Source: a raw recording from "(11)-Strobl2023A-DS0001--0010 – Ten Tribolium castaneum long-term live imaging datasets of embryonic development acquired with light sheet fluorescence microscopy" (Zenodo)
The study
A collection of ten untreated transgenic red flour beetle embryos, each imaged from one direction every 6 min for 4 h during blastoderm formation. Six express mRuby2-tagged alpha-tubulin only; four also express H2B-mEmerald.

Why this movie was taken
It is one reference recording of normal development among the ten, not chosen for a particular event. It shows one living, dechorionated embryo of the double homozygous Gruul #8 line (line and colour assignment are inferred). Green: histone H2B-mEmerald (chromatin). Red: mRuby2-alpha-tubulin (microtubules and free tubulin). No treatment or stimulus. Recording starts about 15-16 h after egg laying (mostly at 20 C). 41 frames, 6 min apart, 0 to 240 min; about 1.29 µm per pixel. Single panel, long axis vertical; which end is anterior and which side faces the camera are unknown. Each frame is a z maximum projection, so depth is lost and the far side is not seen. The preview was intensity-adjusted, possibly per time point, so brightness is not quantitative. The right side is dimmer, probably from one-sided illumination. Bright stationary specks or patches on the surface are probably leftover autofluorescent chorion. Time stamp and scale bar are blacked out.

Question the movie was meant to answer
How do the number, arrangement and appearance of the chromatin and tubulin signals change, if at all, over these 4 h, and is any change uniform across the visible embryo?

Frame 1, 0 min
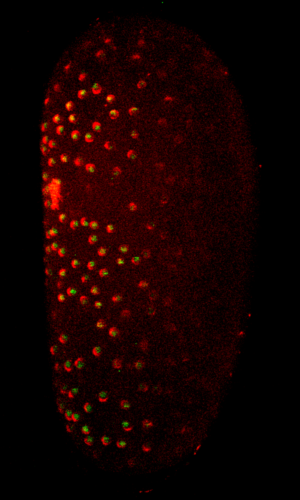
The system is a beetle embryo in its syncytial phase, when nuclei multiply in one shared, yolk-rich cytoplasm without membranes separating them. Each nucleus travels with its own island of cytoplasm and microtubules, a unit called an energid. H2B-mEmerald marks the chromatin, while mRuby2-tubulin marks microtubules plus free tubulin. In other Tribolium embryos, energids reach the surface after several division rounds, keep dividing there in near synchrony, often as waves, and are then enclosed by membranes to form the blastoderm, which later separates into serosa and germ rudiment. This recording asks how nuclear number, spacing and microtubule organisation change through that period, and whether all regions change together.

Energids have already reached or come close to the surface, still sparsely: roughly a hundred are distinguishable, with wide gaps between them. Each concentrates tubulin in a rounded body or crescent about 12 µm across, with compact chromatin usually off-centre. I see no clear spindles with metaphase plates or separating chromatid sets, so most are probably between divisions or near a mitotic transition; one frame cannot decide. Energids look fewer and fainter on the far flank, but that side is dimly lit, so real asymmetry cannot be inferred. The large tubulin-channel patch at the edge is probably chorion.

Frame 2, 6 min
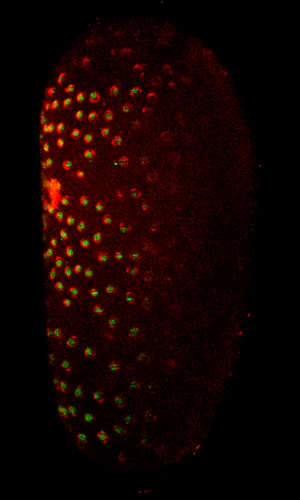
The energids have been carried together through the shared cytoplasm without a visible doubling; roughly a hundred can still be made out. In the half that holds the patch, a recognisable group has moved about 30-35 µm toward the nearer pole while keeping its arrangement, and energids in parts of the other half have moved roughly 15 µm the same way. The formerly empty band near the middle is filling from its far side, making spacing more even there. Neighbours that travel as a block suggest a flow of cytoplasm more than separate movement by each microtubule aster, although asters probably help set the spacing. At 6 min sampling many individuals cannot be matched, and some may instead have risen from deeper yolk.

Chromatin now fills more of many energids, as a broader, often grainy mass cupped or ringed by tubulin, whereas earlier it was a small off-centre cap. This fits nuclei swelling in interphase after a recent division, with microtubules and free tubulin kept around the nucleus; early chromosome condensation could also explain the graininess. A few dimmer energids carry bar-like chromatin, but none shows a convincing spindle or separated chromatid sets. Brightness alone cannot decide, since display scaling may differ between frames.

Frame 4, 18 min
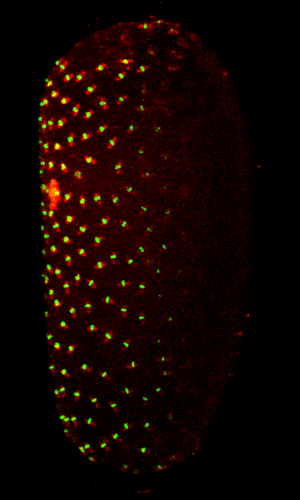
The energids have entered mitosis almost together, and most now hold a spindle at about metaphase. At 12 min the chromatin still filled rounded, grainy nuclei, with tubulin gathering into caps on opposite sides, as expected when duplicated centrosomes separate. By 18 min it has condensed into compact clumps or short bars, many flanked by two tubulin-rich half-spindles. Many spindles lie in the plane of the surface, which would keep both daughters there.

This supports nuclear swelling followed by condensation, though the graininess at 6 min may already have been early prophase. Near-synchrony probably reflects Cdk1 oscillations coupled through shared cytoplasm. It is not perfect: one energid beside the chorion patch still looks rounder, and plates in the half opposite that patch look sharper, perhaps slightly ahead, though spindle tilt could mimic this.

No doubling or separated chromatid sets are clear. Extra spots toward the dim flank and poles may simply be condensed chromatin becoming detectable, or energids still arriving.

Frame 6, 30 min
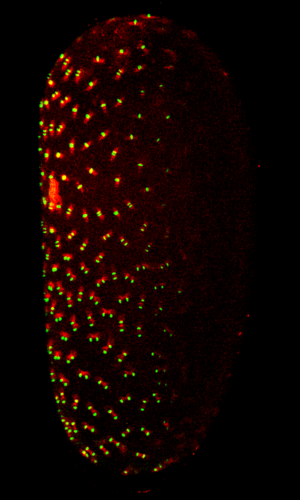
The energids have passed from synchronous metaphase into anaphase as a wave, led by the half farther from the chorion patch. At 24 min nearly all still held sharp metaphase plates. By 30 min the leading half shows chromatid sets about 8-11 µm apart, with tubulin now largely between them, as expected of an elongating central spindle. Past the middle the sets are only just parting, and many energids beyond the patch remain in metaphase. The wave is not a simple sweep, because some energids near the far end have also begun anaphase. This supports the earlier hint that one half was ahead. The lag probably reflects local timing of APC/C activation and Cdk1 decline.

Energids from the patch to mid-embryo also moved about 20 µm toward the leading half, nearly all of it after 24 min, while those toward either pole moved only about 5-10 µm. This suggests internal flow, crowding the dividing zone. In Drosophila, cortical contractions drive such cytoplasmic flows (PMC10645513); the same mechanism at mitotic exit is a guess here.

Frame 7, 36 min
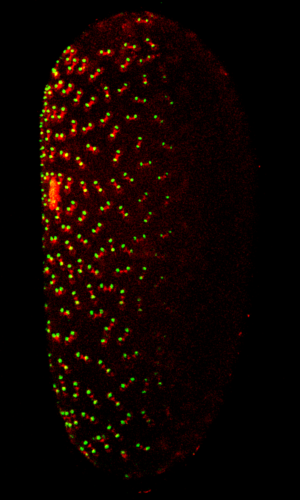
The energids have now carried anaphase through the whole visible surface, so nearly every one has two separate chromatin masses. Beyond the chorion patch, the energids that held metaphase plates or barely parted sets at 30 min now show well-spaced sets joined by dense tubulin, the central spindle, with a fainter tubulin halo around many sets, probably astral microtubules. The leading half has advanced to late anaphase or telophase: its sets lie farther apart, still compact, and the tubulin between them has shrunk to weak remnants. The lag between halves is thus about one frame, and chromatin number has roughly doubled. Without a membrane marker, I cannot tell whether the daughters are partitioned.

The internal flow has reversed. Mid-embryo energids moved about 40 µm back toward the trailing half, well over one internuclear spacing, and those near the ends only about 10-20 µm, sliding past the stationary patch while the egg outline barely changed. A cortical contraction following the wave of mitotic exit could pull first one way, then the other, but that is a guess.

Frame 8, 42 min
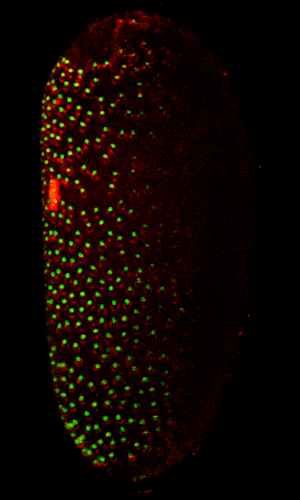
The energids are leaving mitosis, the half farther from the chorion patch still ahead. There, most sister pairs have separated into evenly spaced single nuclei, with chromatin compact or slightly swollen and off-centre against a tubulin crescent or ring. This is early interphase and closely resembles 0 min, supporting the idea that the movie opened just after a division and suggesting a cycle of roughly 40 min. In the trailing half, sister sets have parted from about 11 to 15 µm, and the continuous central spindle has broken into small remnants between them, as expected in telophase. Similar midzones and asters in other syncytial insect embryos help space daughter nuclei.

The flow has turned again: recognisable trailing pairs shifted about 15-25 µm toward the leading half near the pole and about 40-45 µm near the middle, leaving sparse zones at the polar shoulder and beside the patch. This back-and-forth suggests a contractile cortex or yolk, though neither is labelled.

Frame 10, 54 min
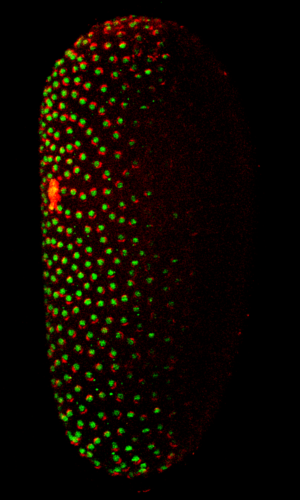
The energids have finished mitosis and settled into interphase across the whole visible surface, so the lag between halves is no longer obvious. By 48 min the midzone remnants in the trailing half had largely gone, leaving compact chromatin at the edge of tubulin crescents or rings. From 42 to 54 min the chromatin has swollen from about 5.5 to 6.5 µm and now looks grainy, with tubulin drawn into tight caps against it. This repeats the swelling seen at 6 min, roughly 45-50 min earlier. Swelling fits chromatin decondensing as re-formed nuclei import protein, probably while replicating DNA.

The energids have also refilled the polar shoulder and the gap beside the patch, now fairly evenly spaced. Nuclei did not divide again, and recognisable groups moved back toward the trailing pole, by about 10 µm after 48 min in the trailing half and middle, so returning flow plus mutual spacing by microtubule asters is the likely cause. Small H2B-positive specks between nuclei remain unexplained; chromatin fragments are one possibility.

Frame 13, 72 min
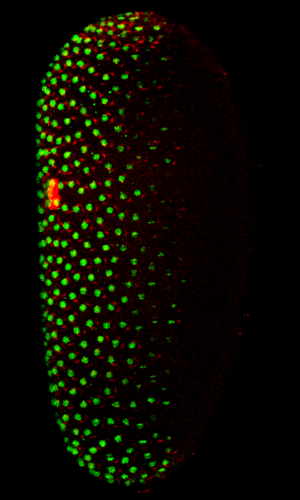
The energids have moved through interphase into what looks like preparation for another mitosis, without dividing. Through 66 min most nuclei still wore one or two tubulin crescents. By 72 min those had shrunk to small caps, often a pair on opposite sides of a large, grainy nucleus. This resembles 12 min and fits duplicated centrosomes separating in late interphase or early prophase, while the grain may be chromosomes starting to condense. I see no metaphase plates, and no clear lag between halves.

Early-interphase stages recurred after about 42-48 min, but this later stage recurs only after about 60 min, so the present interphase seems to be running more slowly than the previous one. Longer interphases are common in late syncytial cycles of other insects, but stage matching by eye is only approximate.

Flow continues, but now diverges: energids drifted about 15-20 µm toward the trailing pole near that pole and about 10 µm near the patch, slowing after 66 min, while those in the leading half drifted about 10 µm the other way, toward their own pole. Such spreading from the middle would help even out the layer. Some H2B-positive specks move with the energids, so they probably lie within the embryo rather than on the chorion.

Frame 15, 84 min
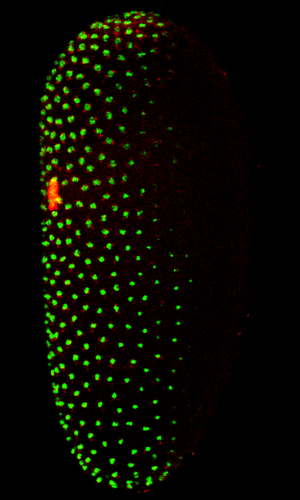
The embryo is entering another mitosis, again led by the half farther from the chorion patch. At 78 min most nuclei were still broad and grainy, with tubulin now in small caps. By 84 min chromatin in the leading half has condensed from about 8 µm across to compact clumps of roughly 6 µm, consistent with prometaphase or early metaphase. Toward and beyond the patch, nuclei remain larger, about 7 µm, and lobed, with dark gaps and often paired tubulin spots, fitting prophase with separated centrosomes. A lag in the same direction as last time suggests a persistent regional difference in Cdk1 activation.

Nuclei have not divided, and clear spindles are scarce. Clear metaphase came at 18 min in the last division, so metaphase to metaphase will probably exceed 65 min this time.

Flow has become slight, so neighbours are easy to follow. The H2B-positive specks had largely vanished by 78 min, perhaps by dispersing or sinking deeper.

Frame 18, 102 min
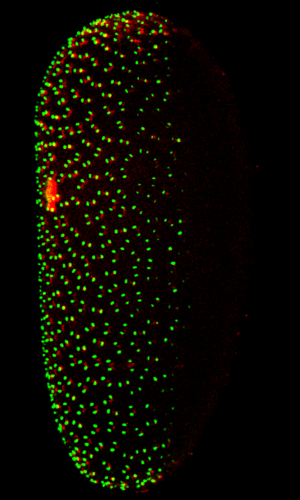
The embryo has driven every visible energid through another division, again as a wave led by the half farther from the chorion patch. At 90 min chromatin was compact nearly everywhere. By 96 min the leading half had separated paired chromatid sets, while around and beyond the patch metaphase plates persisted with tubulin on both faces. Within the leading half, many nuclei toward the brightly lit flank were also still undivided, so the front is not simply end to end. By 102 min the remaining plates have split into sets about 8-11 µm apart, with tubulin between and beside them as expected of central spindles. The leading half has moved on to more widely spaced sets with weaker tubulin. Visible chromatin bodies have roughly doubled.

Anaphase returned after about 66 min in both halves, and the lag remains about one frame, supporting a stable regional offset in a shared mitotic oscillator.

Most trailing pairs lie almost where their metaphase plates were, so flow there is much weaker than at 30-36 min. Denser energids or a stiffer cortex might resist it, but neither is measured.

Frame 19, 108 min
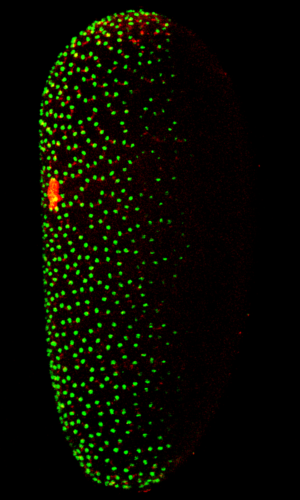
The embryo is leaving mitosis, and most daughter nuclei are re-forming without further division. In the half farther from the chorion patch, the narrow, oval chromatin masses of 102 min have become rounder and broader, about 5-6 µm across and sometimes slightly lobed. This fits telophase chromosomes decondensing inside new nuclear envelopes. Sisters there have spaced out enough that pairs are hard to pick out, and tubulin between them has mostly dwindled to small spots, probably the last midzone remnants. Around and beyond the patch, sister sets have also moved apart, but tubulin remains more obvious between them, so that half still lags slightly.

Unlike at 42 min, few nuclei wear a clear tubulin crescent. Smaller microtubule arrays around more numerous nuclei might explain this, but display scaling could too.

Many nuclei stay near their earlier positions along the embryo, without the roughly 40 µm surge that accompanied the last mitotic exit. This supports weaker flow so far in this cycle. Membranes between daughters cannot be assessed with these markers.

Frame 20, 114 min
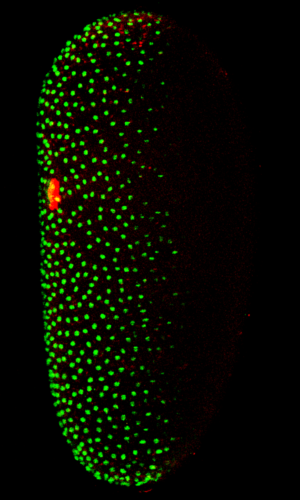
The embryo has finished this division and is settling into interphase, with no nuclei in mitosis that I can see. In the half farther from the chorion patch, chromatin is slightly broader than at 108 min and often lobed or kidney-shaped. That fits decondensing chromosomes inside re-formed envelopes that have not yet smoothed into round nuclei. Around and beyond the patch, the tubulin between sisters has mostly faded, as expected when midzone microtubules disassemble, so the one-frame lag is nearly gone. Some tubulin spots remain near the trailing pole.

The post-mitotic surge has now come, later than expected and smaller than last time. The whole nuclear layer has slid toward the leading pole, by about 20 µm from the patch to mid-embryo and 5-10 µm near either pole, while the patch stayed put. The direction matches the 36-42 min surge, but the reach is about half. A contractile response to mitotic exit could drive both, although the cortex is unlabelled. Mutual spacing by microtubules probably contributes, but clear asters are not resolved.

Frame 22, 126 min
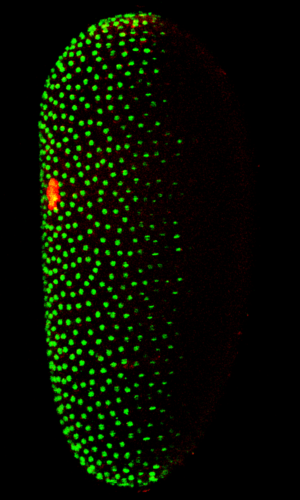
The embryo remains in interphase while internal flow carries its nuclear layer back toward the trailing pole. Recognisable rows keep their neighbours but shift about 20 µm in the middle of the embryo and only about 5 µm near either pole, past the stationary patch. Over much of this region, movement is faster in the first 6 min than in the second. Nuclei have refilled the sparse trailing shoulder and now look denser along that pole, without visible division. This cancels most of the surge seen at 114 min and repeats the return flow seen before 54 min, so the back-and-forth after mitotic exit is smaller than last cycle but not absent. In Drosophila, nuclei likewise migrate together after each metaphase and then move partly back (PMC8641897). A contractile response remains possible, though unmeasured.

H2B-mEmerald marks broad, lobed nuclei, some with dark clefts, while tubulin is limited to faint spots, probably centrosomal arrays, at some nuclear edges. This lobing began soon after division, so incomplete nuclear rounding is more likely than prophase. I see no regional lag.

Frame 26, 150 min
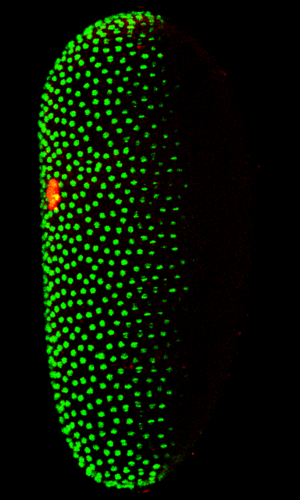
The embryo stays in interphase, with its nuclear layer now drifting slowly instead of surging. Rows keep their neighbours throughout. Those between the patch and the trailing pole slide about 5 µm toward the middle, under half a nuclear spacing, and those in the leading half slide about 5 µm the opposite way, so the two halves converge slightly on mid-embryo. The movement is spread over all 24 min, as if strong post-mitotic flow had relaxed and the layer were evening out its density. Toward the dim flank, more nuclei become detectable. Some probably drifted into view, though display scaling could contribute.

Nuclei remain single, broad and lobed, with faint tubulin spots beside some, and I see no metaphase plates or regional lag. Beside the patch, one apparently dividing body is two neighbours that drew together and now touch, with a few smaller nuclei crowding close to them.

About 50 min have passed since anaphase. Nuclei were still uncondensed at the comparable point last cycle, so this does not yet show a longer interphase. Late DNA replication or early mitotic preparation are both possible, and enclosure by membranes cannot be judged.

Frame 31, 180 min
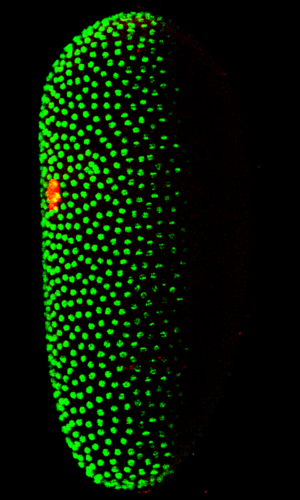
The embryo has stayed in interphase throughout, now about 80 min after anaphase. The last anaphase-to-anaphase interval was about 66 min, so this cycle has clearly lengthened, as in late syncytial cycles of other insects; in a cricket, mean cycle length rose from 49 to 87 min over four cycles (PMC9259616). Slower replication or checkpoint restraint of Cdk1 could be responsible. Nuclei remain single, slightly broader and fuller than before. Many along the dim flank show patchy chromatin with dark gaps, which could be uneven decondensation or early condensation. Neither metaphase plates nor a regional lag is visible.

Flow has almost stopped: rows between the patch and trailing pole keep their neighbours and drift only about 4 µm toward the leading half, and rows in the leading half hardly move.

The exception is near the patch, where about six nuclei draw together, mainly after 162 min, into a tight cluster while surrounding nuclei hold their spacing. They include the touching pair seen at 150 min and were separate and normally spaced at 120 min, so the cluster comes from whole nuclei rather than stray fragments. Several look smaller than their neighbours. Local failure of microtubule spacing, or abnormal nuclei gathering before removal, are possibilities; no paired anaphase sets suggest division.

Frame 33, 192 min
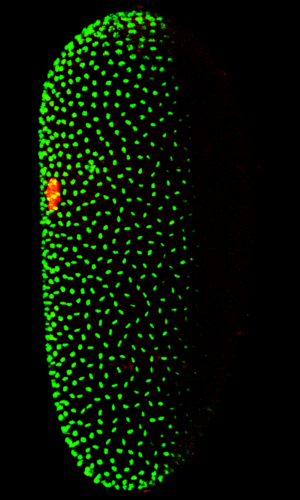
The embryo has ended its long interphase and entered another mitosis, again as a wave. At 186 min chromatin was already compact in the half farther from the chorion patch, most clearly toward the dim flank, while nuclei around and beyond the patch were still broad, with dark gaps, as in prophase. By 192 min most visible nuclei have gone from about 8 µm across to bars roughly 5 µm thick, metaphase plates seen edge-on. Near the trailing pole chromatin stays rounder and clumped, so that region probably lags, though tilted plates could contribute. The patchy chromatin at 180 min was therefore probably early condensation.

Edge-on plates imply spindles lying in the surface plane, although tubulin shows only faint spots. No sets have separated, so anaphase-to-anaphase will exceed 90 min, against about 66 before. Neighbours hardly moved.

The cluster near the patch first tightened into a rosette with a hollow centre, then condensed at the same time as its neighbours into an irregular clump without clear plates. Its nuclei therefore still follow the shared mitotic signal, although their arrangement is abnormal.

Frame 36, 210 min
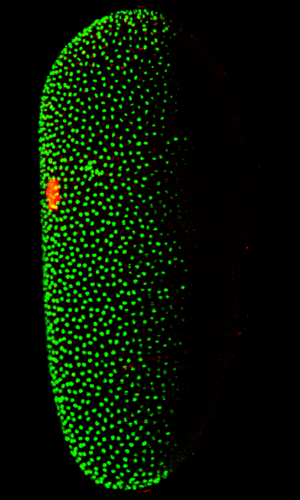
The embryo has completed another nuclear division, with mitotic exit spreading from the leading half near the dim flank. By 198 min sister chromatid sets there were already well apart, while toward the lit flank they were only just parting. Metaphase plates persisted around and beyond the patch and at the leading pole, so the wave runs diagonally and reaches both poles late, rather than simply end to end. At 204 min most of the surface had divided, but chromatin near the trailing pole was still bulky or only just separating. By 210 min that region has caught up.

Visible nuclei have roughly doubled, and in the middle of the embryo they have rounded and swollen slightly since 204 min, to about 5 µm, fitting envelope re-formation and decondensation. Anaphase returned after about 102 min, against 66 before, so the cycle is clearly slowing. I see no large flow surge, though many daughters cannot be matched. Some bodies in the clump near the patch formed short bars at 198 min, and the clump loosened into two groups with more bodies by 210 min. Its nuclei probably attempted division, but I see no clean paired sets.

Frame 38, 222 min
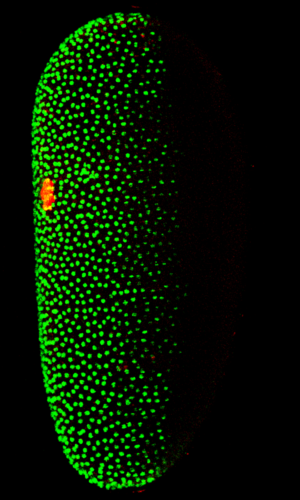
The embryo is returning to interphase after its latest division, and the regional lag is closing. At 210 min, nuclei between the patch and the trailing pole were still small and often oval, with tubulin specks between many of them, probably midzone remnants. By 216 min they had become rounder and broader, and by 222 min most specks had faded and nuclear size is similar across the lit surface. This fits decondensation inside re-formed envelopes and midzone disassembly. I see no metaphase plates.

The sideways step after 216 min is not flow, because the patch and edge debris move with it, so the whole egg shifted. Relative to the patch, the trailing half and middle, including the abnormal cluster, moved about 5-6 µm toward the leading half by 216 min, then returned partway. Post-mitotic flow therefore persists in the same back-and-forth pattern, but far weaker than in the first cycle. A denser layer or stiffer cortex could damp it; membrane formation is another possibility these markers cannot test.

The cluster remains irregular and tightly packed while its neighbours stay spaced, so the defect has outlasted a division.

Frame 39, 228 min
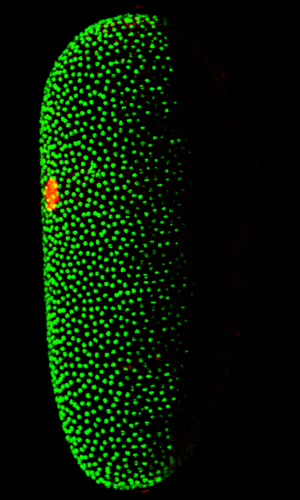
The embryo has settled into early interphase, about 24-30 min after its latest anaphase, and its nuclei do not divide. In the leading half, rows keep their neighbours and H2B-mEmerald still marks single, rounded or slightly lobed nuclei about 5.5 µm across. Swelling has therefore slowed or paused, although nuclei were broader, about 8 µm, late in the previous interphases. Tubulin specks are scarce, and I see no regional lag.

The whole egg shifted sideways again, because patch and debris moved back about 5 µm. Nuclei went roughly 4 µm further toward the dim flank, and the lit edge drew closer to the patch. A slight roll of the embryo or retraction from its shell could explain this, as could weak flow.

The abnormal cluster moved about 3 µm toward the trailing pole, against only about 1 µm for leading-half rows. It thus continues its return, supporting weak, regionally uneven post-mitotic flow. Its neighbours stay spaced, so the defect persists.

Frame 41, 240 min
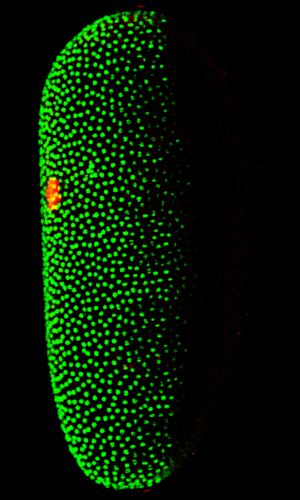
The embryo ends the movie in interphase, about 36-42 min after its latest anaphase, with a nearly stationary nuclear layer. Rows keep their neighbours and move about 1 µm or less per frame, and the abnormal cluster scarcely shifts, so its return has stalled and post-mitotic flow has largely died away.

Nuclei stay single, rounded or slightly lobed, and just under 6 µm across, with no condensed plates or regional lag. At a similar stage last cycle they were about 7 µm, so these nuclei may be plateauing at a smaller size, perhaps because each now shares less cytoplasm. Further swelling could still follow.

Over 4 h, three division waves turned roughly 100-150 visible energids into about 900 closely spaced nuclei, with typical nearest-neighbour spacing falling from about 23 to 9 µm, while anaphase-to-anaphase intervals lengthened from about 66 to 102 min. Spindles and crescents gave way to faint tubulin spots, though display scaling prevents quantification. Neither cellularisation nor a serosa-germ rudiment difference can be established here.

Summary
The beetle embryo multiplies its nuclei in shared cytoplasm. Each energid pairs chromatin with microtubules, which segregate chromosomes and probably help space daughters. At 0 min, roughly a hundred energids were visible, sparse and capped by tubulin crescents. Three division waves followed, probably divisions 10 to 12 given the stage at which recording starts. In the first, metaphase came at 18-24 min and anaphase at 30-36 min. In the second, anaphase ran from 96 to 102 min, and in the third from about 198 to 204 min, with trailing regions finishing by 210 min. Chromatin condensed into plates, split and swelled again each time. Anaphase-to-anaphase intervals lengthened from about 66 to 102 min, each uncertain by several minutes at this sampling; three sibling recordings lengthened similarly, from about 65-80 to 95-120 min. Slowing through replication or checkpoint control of Cdk1 is plausible but untested. Internal flow shifted mid-embryo energids back and forth by about 40 µm around the first mitotic exit, about 20 µm around the second and 5-10 µm around the third. By 240 min, about 900 nuclei sat closely spaced in interphase and nearly still. Membrane enclosure could not be seen.

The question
The movie answers this partly. Visible chromatin bodies roughly doubled in each wave, from about 150 through 300 and 500 to 900, clearest around 30-42, 96-108 and 192-210 min, and typical spacing between neighbours fell from about 23 to 9 µm, becoming fairly regular (compare 0, 108 and 240 min). Chromatin cycled between broad nuclei, about 8 µm late in interphase, and compact plates. Tubulin changed from crescents (0, 42 min) and spindles (18-36 min) to faint spots. The debris in the same channel stayed bright, so display dimming alone is an unlikely cause, but bleaching cannot be separated from a real fall and no claim about amount is safe. Division was nearly uniform: every well-lit region took part, with lags of one to two frames. Spacing was less uniform, with temporary gaps at 42 min and a lasting cluster by 180 min. The dim flank and far side remain unresolved, as do axis identity and tissue fate.

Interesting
First, mitotic exit began in the same half in all three waves, although in the second and third the lit flank also lagged, and the third reached both poles late. This could mean a regional bias in Cdk1 timing. I am confident of the lag, less so of its cause; illumination heating is less likely, since the brighter flank divided later. Cdk1 biosensors, faster sampling and reversed illumination would test it.

Second, flow reversed around each mitotic exit and weakened with each cycle; it was also weaker at the third division in two of three sibling recordings. In Drosophila, nuclei also move together after metaphase and partly return, in a damped way (PMC8641897). A contractile cortex damped by denser nuclei, or by new membranes, could explain this. I am confident of the trend, not the cause. Myosin, actin and membrane markers, with myosin inhibition, would test the mechanism.

Third, about six nuclei, separate and normally spaced at 120 min, gathered near the patch after 132 min, mainly after 162 min. They condensed in step with their neighbours, loosened into two groups without clean paired sets, and stayed clustered. Failed spacing or faulty division are possible. I am sure the cluster persists, but not why. Similar clumps appear in at least one sibling embryo, so this is not unique. High-resolution z-stacks, with lamin, centrosome and DNA-damage markers, would help.

